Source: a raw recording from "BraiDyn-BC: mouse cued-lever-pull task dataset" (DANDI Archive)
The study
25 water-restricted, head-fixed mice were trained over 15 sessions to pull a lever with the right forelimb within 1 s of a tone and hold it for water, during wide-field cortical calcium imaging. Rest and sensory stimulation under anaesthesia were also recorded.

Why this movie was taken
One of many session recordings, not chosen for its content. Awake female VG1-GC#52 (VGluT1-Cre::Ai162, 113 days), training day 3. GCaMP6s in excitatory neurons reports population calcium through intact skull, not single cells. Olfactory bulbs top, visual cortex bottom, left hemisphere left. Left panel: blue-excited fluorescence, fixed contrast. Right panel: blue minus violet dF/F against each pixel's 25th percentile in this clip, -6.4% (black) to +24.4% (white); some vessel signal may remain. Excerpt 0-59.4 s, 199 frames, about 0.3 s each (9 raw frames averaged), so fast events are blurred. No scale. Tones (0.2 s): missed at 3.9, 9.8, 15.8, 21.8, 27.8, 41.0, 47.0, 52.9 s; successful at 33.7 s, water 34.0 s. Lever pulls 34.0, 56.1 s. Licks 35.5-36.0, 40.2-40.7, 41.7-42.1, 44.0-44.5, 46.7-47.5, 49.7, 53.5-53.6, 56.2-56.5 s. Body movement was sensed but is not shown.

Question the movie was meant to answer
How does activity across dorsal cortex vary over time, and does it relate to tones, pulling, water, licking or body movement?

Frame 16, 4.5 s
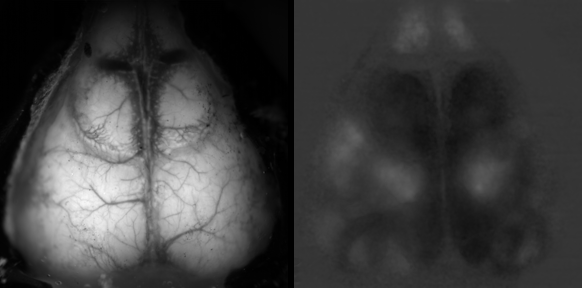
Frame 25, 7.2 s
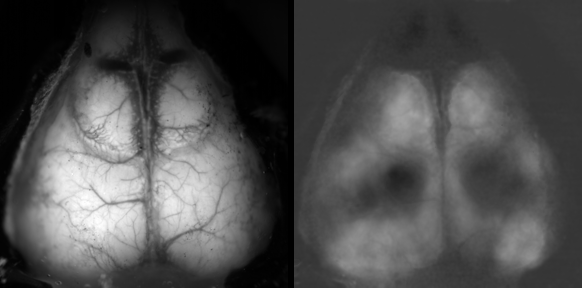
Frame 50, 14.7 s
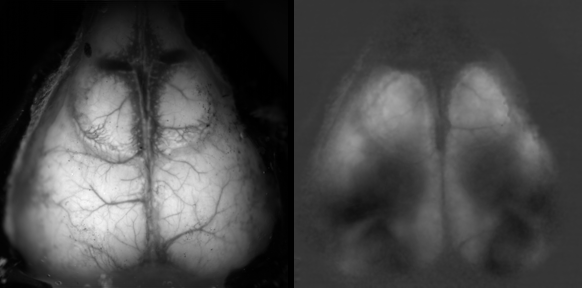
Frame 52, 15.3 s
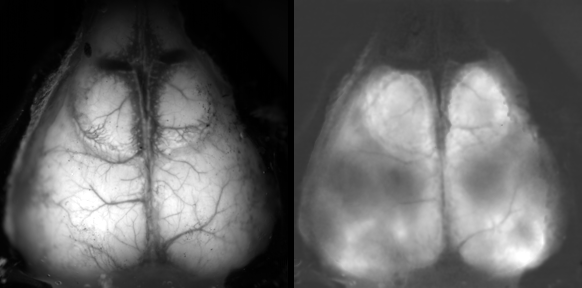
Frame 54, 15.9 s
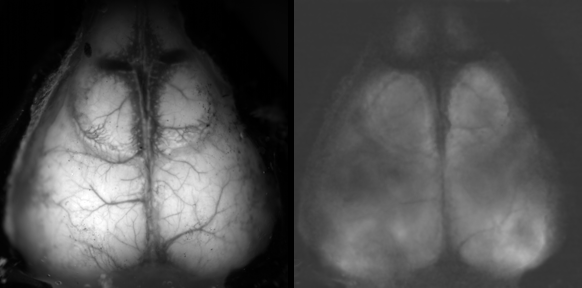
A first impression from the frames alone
The olfactory bulbs join a two-way alternation with cortex, including dips below reference. Seen: the bulbs are active with probable trunk areas at 3.3, 9.9, 16.8 and 35-50 s, and look below reference during frontal-retrosplenial activity at 6.6-8.4, 20.1 and 26.4-27.0 s. The association is therefore two-directional, although bulbs and trunk can separate (31.2, 39.6 s). Established: sniffing, neuromodulators and feedback alter bulb activity. Inference: a shared sniffing-arousal state may switch bulb output together with body-related cortex. The bulbs are dim in raw fluorescence, so a small offset or blood change could be exaggerated in dF/F.

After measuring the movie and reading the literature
Smell centres brighten with movement, rest low otherwise
In six one-minute clips from four awake mice, the olfactory bulbs brightened with, or up to about 0.6 s after, the body-related cortex when the animal moved; the proposed opposite swing against frontal cortex was small and held up in only two of the six clips.

Olfactory bulb output depends strongly on breathing, because each inhalation drives mitral and tufted cells even without an odour. The first reader proposed that the bulbs join a two-way alternation: up with trunk cortex, below reference with frontal and retrosplenial cortex. The tests that would settle the cause (breathing, pupil, violet light alone, GCaMP-negative mice) could not be run, and the general two-way claim came out against.

The upward half is solid. In 6 of 6 clips from four mice the bulb follows hindlimb/trunk cortex (r 0.48-0.78), 0.3-0.6 s later in 5 of 6 and without delay in the rest clip. It also follows body movement.

The downward half is small and conditional. At 6.3-8.4 s both bulbs dip about 1.3% while nearby bone stays flat. Blue light alone shows it, about 50-60 counts against rises of 240-370. The reference is the clip's own 25th percentile, so a quarter of frames must be negative. Their timing is still not random in this movie: 83% of 29 frames with frontal/retrosplenial high and trunk low are below reference, against 28% of 43 with both low (p=0.022). But the bulb mostly just sits at its floor; only 2 of 8 quiet frontal peaks have a true trough.

Several results speak against an alternation. It disappears after 34 s, when bulb and retrosplenial cortex rise together (r=0.60). Bulb-retrosplenial opposition appears in 0 of 5 other movies. After removing two seconds of trunk history, bulb-frontal opposition remains in 2 of 6, and two other clips of this same mouse do not show it. With trunk cortex quiet for 1.8 s, 3 of 5 other clips have a higher bulb during frontal/retrosplenial activity. The dip association reaches significance in blue alone in none of the other five.

The best explanation for the rises is movement- and arousal-linked sniffing. This is inferred: published sniff bursts raise whole-bulb GCaMP in clean air (PMC3610170), and this dataset's paper says the bulb follows pupil dilation together with retrosplenial and visual areas. Between bouts the signal decays to a floor. That accounts for part of the bulb-frontal opposition here, predicting -0.17 of the observed -0.33. The rest is unexplained, and frontal cortex is more variable in quiet periods in only 3 of 6 clips.

Averaging to 0.3 s limits lags to one frame and hides single sniffs; damping of dim pixels alters bulb amplitude; one-minute excerpts give few independent events. Full sessions with breathing and pupil, and violet light examined in the bulb, would decide whether the two-clip remainder is real.

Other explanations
1. A bulb decrease coupled to frontal activity independent of movement (feedback, neuromodulators). For: 2 of 6 movies after removing HL history. Against: 4 of 6 show none, including two clips of the same mouse; gone after 34 s; dips about a sixth of the rises. About 0.15.
2. Sniff slowing or pause around frontal bursts. For: bulb at its floor at 8 of 8 quiet frontal peaks. Against: a true trough in only 2 of 8; the averaged 0.3 s lead is a single frame. Untestable without breathing. About 0.15; overlaps with the best explanation.
3. Blood, display or reference artefact. For: dim bulb; percentile reference forces about 25% negative frames; violet not seen; in the five other movies the dip association is not significant in blue alone. Against, in the main movie: blue alone shows the dips (p=0.022), bone flat, scattered frontal light would have the opposite sign. About 0.1 for the dips, 0.03 for the rises.
4. Motion: shifts <=0.05 px, r with bulb -0.04 and -0.10 (main). Under 0.02; focus not measured.

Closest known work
Nearest: PMC3610170 (opened). Same: whole-bulb GCaMP in mitral/tufted cells of awake head-restrained mice rises with sniff bursts, even in clean air, and the authors argue against hemodynamics or movement. Differs: bulb only. 
PMC12307678 (opened): same dataset, OB follows pupil; no lag, dip or frontal opposition in passages read. 
PMC10592480 (opened): hindpaw cortex active in locomotion, frontal fluctuations larger at rest; no bulb passage returned. 
PMC5648115 (opened): wide-field GCaMP connectivity with bulb seeds; anterior-posterior anticorrelation under anaesthesia; no bulb-trunk lag or dips in passages read. 
PMC7378796 (opened): bulb output locks to sniff rhythm without odour. 
PMC6306510 (abstract only). 
LEFT AS NEW: the 0.3-0.6 s lag of bulb behind trunk cortex in one wide-field view (5 of 6 clips), and a possible movement-independent bulb-frontal opposition in 2 of 6.

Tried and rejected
Motion and repeated frames. Scattered frontal light: wrong sign. Percentile reference alone: it explains negative values but not their timing in the main movie (p=0.022). General bulb-retrosplenial opposition: 0 of 5 others. General bulb-frontal opposition: 2 of 6 after removing HL history. My earlier reading that the bulb drops just before frontal peaks: withdrawn, only 2 of 8 quiet peaks are true troughs in the main movie, and 2 of 2, 3 of 5, 2 of 5, 6 of 8 and 0 of 2 in the others (rec_16130924, 16130660, 16131077, 16130682, 16130913), partly decay after movement. My explanation that frontal cortex varies most when quiet: 3 of 6 only. Violet reconstruction in the bulb: not attempted, dim-pixel damping unknown. Literature searches gave no report of bulb-frontal opposition; they match titles and abstracts only.

